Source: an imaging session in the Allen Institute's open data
# A visual cortex that goes quiet as the mouse starts to act

About a quarter of a second before this mouse's tongue touched the water spout, her primary visual cortex was already falling quiet. Six neurons in ten were suppressed, firing dropped by roughly half, and a second later the circuit was overshooting its usual level. This happened for a single mistaken lick, with nothing new on the screen and no water to be had. The cause may be the lick itself or something that goes with it, such as braking or squinting.

The same tissue was busy when there was nothing to see. A fifth of its neurons were most active in the blank gaps between pictures, each after particular pictures. In this animal, looking at grey left the cortex well informed about the picture, while the start of a response found it briefly muted.

## The circuit and the task

Primary visual cortex receives the eye's signals through the thalamus, mainly in layer 4, and passes them up to layers 2 and 3. Inhibitory neurons, and inputs that report movement and arousal, set how strongly it responds.

This recording followed 3,953 neurons in a block 400 µm wide, at eight depths from 46 to 321 µm, about 9.5 times a second. Excitatory and inhibitory neurons alike carried a fast calcium indicator tethered to the cell body, so the two cannot be told apart. Activity is given as ΔF/F, the percentage rise in fluorescence above a cell's baseline. "Firing" is an estimate from that signal.

The sparse top plane probably lies where layer 1 meets layer 2. Cell bodies were small and crowded down to 246 µm and larger again at 321 µm. I take 246–283 µm to be near layer 4, and the deepest plane may touch layer 5, but no marker confirms this.

The mouse, a female of five and a half months, was at a training stage of the Allen Institute's change-detection task that uses natural pictures. One of eight pictures flashed for 0.25 s, followed by 0.5 s of grey, over and over. Licking within about 0.75 s of a change of picture earned water. The hour of task was flanked by five-minute periods of grey and followed by ten showings of a 30 s film.

She knew the rule but was slow. She answered 154 of 293 changes within about a second, typically at 0.6 s, and licked after only about 8% of comparable repeats. Long bouts of licking, which I take to be rewarded drinking, followed 108 changes. Another 47 drew only one to three licks, starting at 0.7 s or later and evidently too late for water. Her cortex had little trouble with the pictures: 92% of cells distinguished among them, and the population identified the picture on essentially every held-out repeat.

## Most of the circuit is suppressed as a lick begins

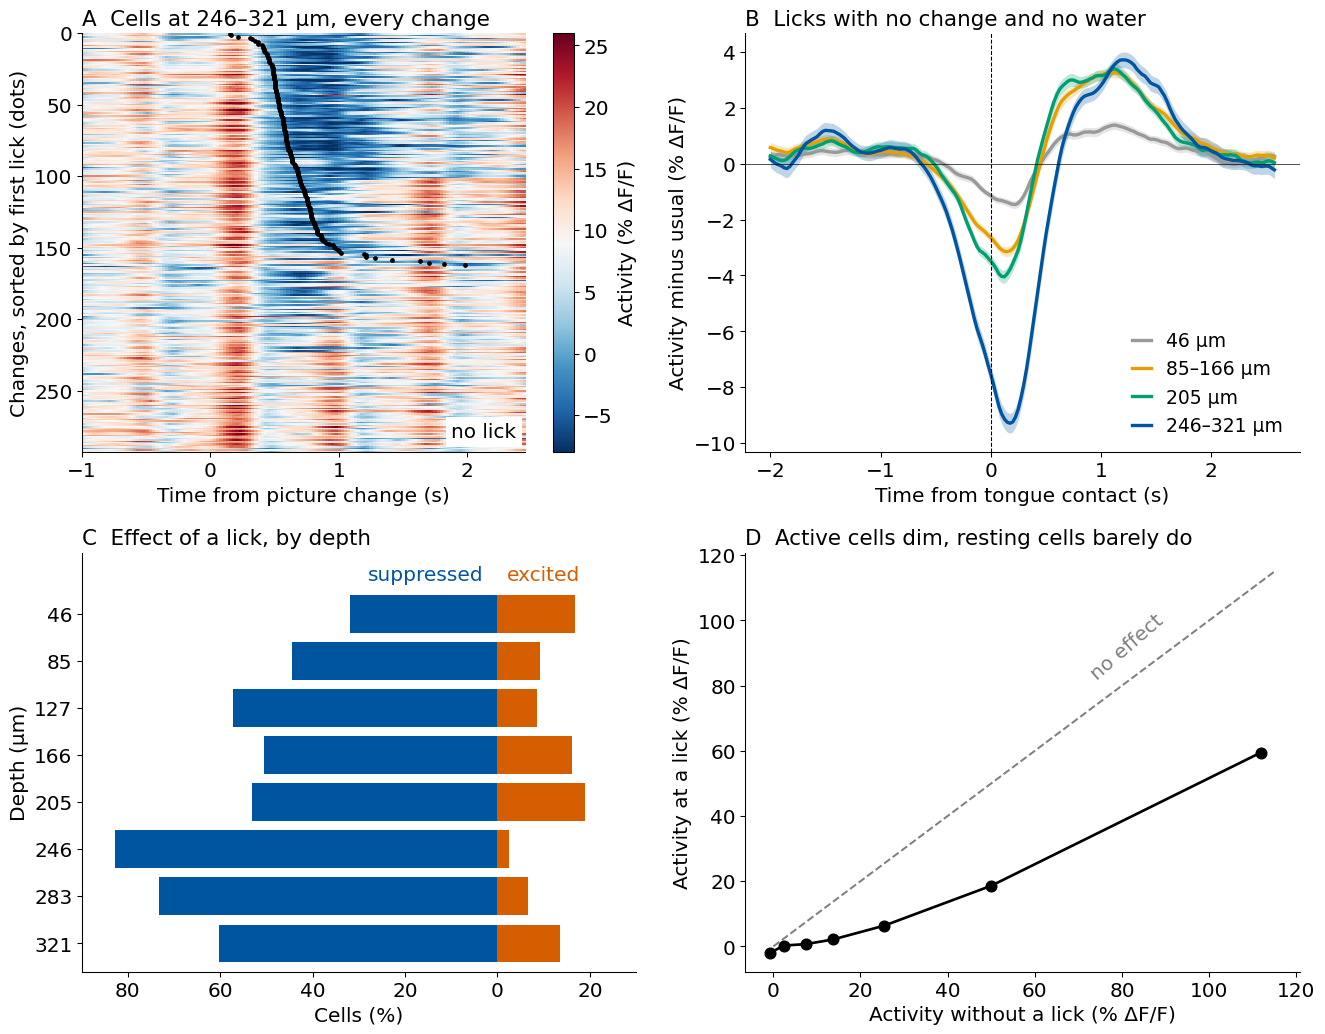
The clearest cases were 180 licks or brief bouts made while the picture was merely repeating. Compared with the same moment of the same picture without a lick, 59% of cells were suppressed and 11% excited. Chance would give 0.5% each way. Population activity fell on 96% of these occasions.

The fall was half complete 0.25 s before tongue contact, deepest 0.15 s after it, and half recovered by 0.4 s. An overshoot then peaked at about 1.2 s (panel B). When the lick came later in the flash cycle, so did the fall.

Every depth took part, but the cells at 246 µm stood out. There 83% were suppressed and only 2% excited, and firing dropped to 31% of its usual level. At other depths it dropped to 45–67%. In the top plane only 32% of cells were suppressed (panel C).

The suppression cut into visual responses. After a rewarded change, cells that respond promptly to that picture rose by only 6% ΔF/F to its second flash, against 22% when the mouse did not lick. By the third flash they had largely recovered, at 21% against 25%, although she was still licking on 98% of trials. The cortex was muted at the start of the act, and continued licking did not hold it down.

Licking can shift the brain under a microscope, but that explains these data poorly. A loss of focus should also dim resting cells. Here cells near rest lost only 1–2 points of ΔF/F, whereas cells that would have been at 50% fell to 19% (panel D). The drop was present in uncorrected fluorescence, and most of the excited cells brightened while the tissue around them dimmed. Nor were the eyes simply shut on every trial: the weakened response to the second flash still identified the picture 78% of the time, against 12.5% by chance.

The cause is open, because running and eye movements were not available for this session. Other work shows that mice in this task slow their running after a change (Garrett and colleagues, 2020), and that running strengthens responses in both visual thalamus and cortex (Aydın and colleagues, 2018). My best guess is that she braked before each lick and that thalamic drive fell with her speed. This would fit a maximum near the presumed input layer. A squint, a shift of gaze or inhibition recruited by the motor command could also contribute. Four stray licks on the grey screen before the task produced no clear suppression, but they are too few to show that the effect needs visual drive.

## The suppression also appears without a lick

On 24 of the 126 changes that drew no lick, the deep cells fell quiet anyway, to a degree within the range of most answered changes. They did so after fewer than 2% of ordinary repeats. These cases form the blue band just below the last licks in panel A.

They were concentrated early. Suppression followed 11 of 19 missed changes in the first twenty minutes, but only 2 of 66 in the last twenty. The fall after answered changes altered far less over the same period.

There may therefore be two kinds of miss. Early on, the mouse seems to have noticed the change and begun a response that never reached the spout. Late in the hour she seems not to have begun one. This is an interpretation, since a lick that fell short of the sensor would look the same. Either way, counting licks probably underestimates what this mouse detected.

## A fifth of the cells report the picture after it has gone

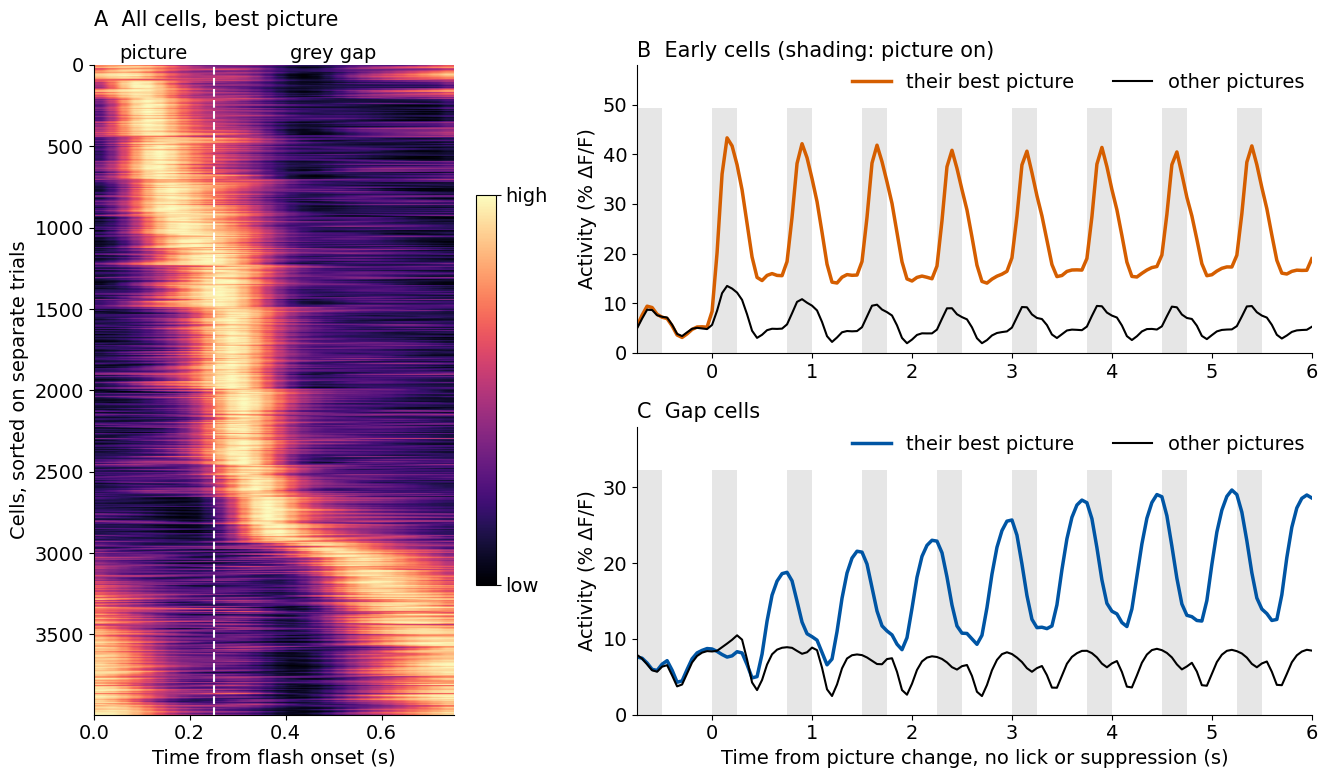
Different cells occupied different parts of the flash cycle (panel A). Counting only cells whose timing agreed between two halves of the trials, 20% peaked early in the flash and 41% peaked as it ended or just afterwards. Another 21% peaked in the later part of the grey gap. These gap cells were found at every depth and were commonest at 246–283 µm, where they made up 26–30% of cells.

Their signal was not calcium left over from the flash. It fell while the picture was on and climbed once it had gone. It was also specific. On held-out trials, gap cells reached 26% ΔF/F after their best picture and 8% after the others, the latter close to their level on a long blank screen. Their rise during a single gap identified the preceding picture 93% of the time. A cell's preferences during the flash said almost nothing about its preferences in the gap (correlation 0.07), although the gap preferences were highly reproducible (0.92).

Repetition weakened early cells but not gap cells. Panels B and C follow 87 changes with neither a lick nor marked suppression. Early cells fired a little over half as much to the second flash as to the first, then changed little. Their fluorescence peaks hardly fell, probably because calcium carried over between flashes. Gap cells climbed from 17% ΔF/F in the first gap to 28% in the eighth, but about two thirds of that climb was a rising floor, as expected from accumulating calcium. Their estimated firing rose by about a third. These cells were identified after several repeats, which favours ones that build up, and cells identified in the first gap held roughly steady.

Earlier work on this task found gap activity mainly in VIP inhibitory neurons, and classed only 1.4% of excitatory cells as suppressed by familiar pictures (Garrett and colleagues, 2020). The criteria and indicator differ here, but a fifth of all neurons is far too many to be VIP cells alone. Many are probably excitatory.

Gap activity could serve as the memory the task requires. On the one occasion when the flashes stopped, at the end of the task, the picture's signature lasted about 1.5 s, ample to bridge a gap. But its strength just before a change did not predict whether the mouse would respond. I suspect a by-product of adaptation: a rebound from picture-specific inhibition, or an afterimage inherited from the retina. That would be compatible with modelling that attributes memory in this task to adaptation (Hu and colleagues, 2021). Cortical cells that weaken and others that strengthen under sustained stimulation are also known, with different inhibitory circuits behind each (Heintz and colleagues, 2022).

## Repeated pictures barely stir the upper layers at first

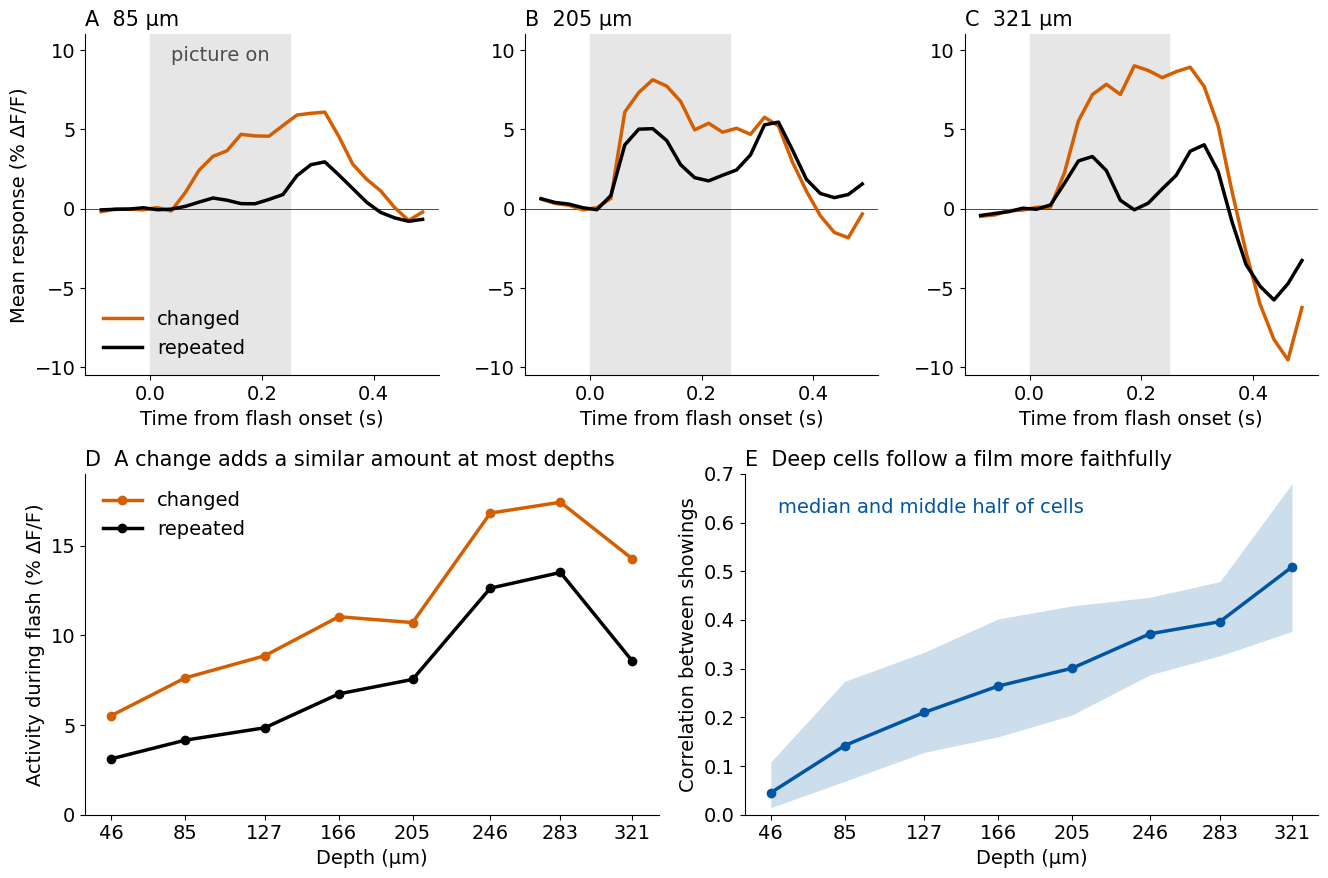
A repeated picture evoked two waves of population activity, peaking about 0.11 and 0.31 s after it appeared. At 205 µm they were similar in size, 5.1% and 5.7% ΔF/F. At 85 µm the first had almost vanished, at 0.7%, while the second reached 3.0%. Early cells made up 28% of the population at 205 µm and only 10% at 85 µm.

A changed picture strengthened the first wave and filled the trough between the two (panels A to C). In all, 55% of cells were more active for a change than for the same picture repeated, and 3% were less active. A change nearly doubled activity at 85 µm, raised it 1.3-fold at 246–283 µm and raised it 1.7-fold at 321 µm.

This does not mean that the upper layers added more. The absolute increase was 3–4 points of ΔF/F everywhere from 85 to 283 µm, and was largest, nearly 6 points, in the deepest plane (panel D). Changes stood out near the surface because repeats evoked so little there.

Adapting synapses along the route from layer 4 upward, together with inhibition that cuts short the response to a repeat, could produce this pattern. The second wave began to rise just before the picture ended, so it may be partly a rebound and only partly a response to the picture's disappearance. Its spacing from the first also resembles the 4–8 Hz rhythm that familiar stimuli evoke in this area (Tang and colleagues, 2023). Longer flashes would be needed to separate these possibilities.

## Fidelity to a film rises steadily with depth

The film revealed an orderly gradient (panel E above). The median correlation between a cell's responses on different showings was 0.04 at 46 µm, 0.14 at 85 µm, 0.31 at 205 µm and 0.51 at 321 µm. It rose at every one of the seven steps in depth. Shuffled timing gave values below 0.03.

Optics would predict the opposite, and the deeper recordings were indeed noisier from frame to frame. Response size explains part of the gradient: among cells with similar-sized fluctuations, reliability rose less steeply, from 0.26 at 85 µm to 0.46 at 321 µm.

The top cells were not blind, since two thirds of them distinguished the task pictures. A plausible reading is that deeper cells follow thalamic input closely, whereas superficial cells need a narrower set of features or the right behavioural state. State probably mattered, because mean activity varied more than twofold between showings of the same film.

## The cortex kept signalling changes after the mouse gave up

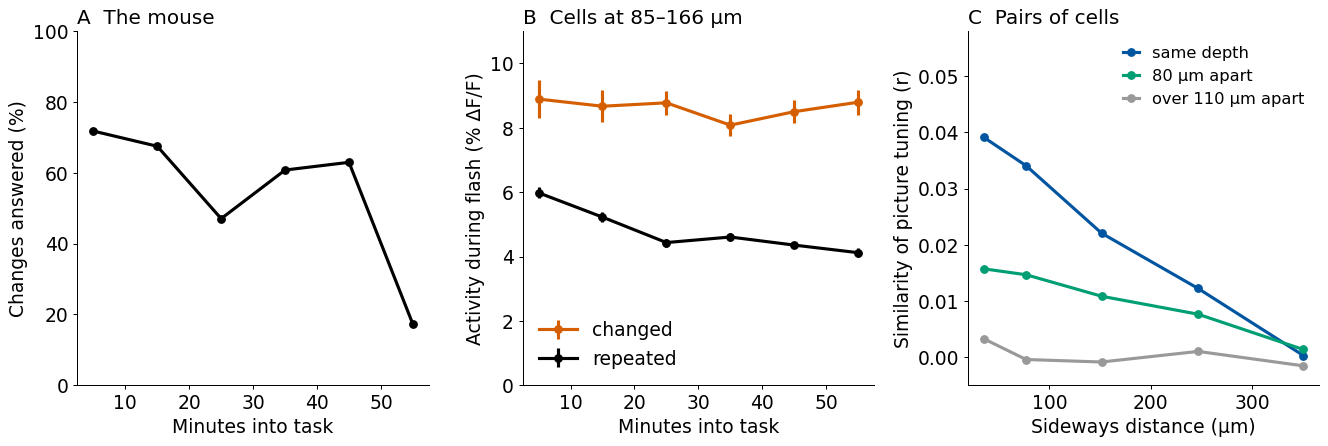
The mouse answered 72% of changes in the first ten minutes and 17% in the last ten (panel A). Her cortex told changes from repeats about equally well throughout, and the difference in mean activity even grew. At 85–166 µm, activity during a changed picture held steady, at 8.9% and then 8.8% ΔF/F, while activity during repeats sank from 6.0% to 4.1% (panel B). Most of that decline came in the first half hour, well before she gave up. At 246–321 µm it was repeats that held, near 11%, while changes rose from 13% to 17%.

Some of the early excess in the upper layers may be the overshoot from frequent licking. Far from any lick the decline was smaller, from 5.2% to 4.1%. The focal planes drifted by less than 1 µm, although the deep ones brightened by about a tenth. Among cells with stable brightness, the ratio of changed to repeated activity still grew from 1.2 to 1.8. Slow habituation or falling arousal could each be responsible.

Misses were seldom failures of this cortex to register the change. Population activity flagged 93% of missed changes and 98% of answered ones, while wrongly flagging 3% of repeats. The extra activity evoked by a change was nearly the same on missed and answered trials, 4.0 and 4.2 points. Deep cells were slightly more active on answered trials, but they were so before the change as well. The decision probably failed downstream, perhaps as thirst waned.

Picture preferences also shifted. The population's tuning correlated at about 0.87 within a twenty-minute stretch, but at 0.67 between the first and last stretches, or 0.70 in cells of stable brightness. A slow change of gaze could do this without any plasticity. Enough was conserved that the patterns of the first ten minutes identified 98% of pictures in the last ten.

## Neighbours share little, and a few cells stand apart

Cells 15–50 µm apart at the same depth had barely similar picture preferences, with a mean correlation of 0.04. This faded to zero beyond 300 µm (panel C). Cells stacked more than 110 µm above one another shared essentially no preference, which fits the intermingled tuning known in rodent cortex. They did share some trial-to-trial fluctuation, about 0.03 against 0.04 for neighbours in one plane. Cells over 300 µm apart sideways still shared nearly 0.02, so much of this belongs to the whole block rather than to a column. The faint local similarity may reflect overlapping receptive fields.

Nineteen cells at the extreme of a continuous range, all between 166 and 283 µm, were much more active during drinking than after unrewarded licks or misses. One at 166 µm averaged 37% ΔF/F while the mouse drank and 7% after licks that came too late. Yet it fired in pulses about 1.5, 2.2 and 3.0 s after the change, at the end of each grey gap, and most of the others also kept time with the screen. They look like visual cells that are unmasked during drinking, perhaps by a change of gaze or inhibition, and need not be signalling reward.

An unusually strong gap cell sat in the top plane, at 46 µm. Over several flashes of one picture it climbed to an average near 100% ΔF/F, while another picture held it below baseline. If it belongs to layer 1, whose neurons are inhibitory, it would supply picture-specific inhibition just as the next flash arrives. That is one way a circuit could damp the expected picture and let a new one through, but it is a guess from one cell in one mouse.

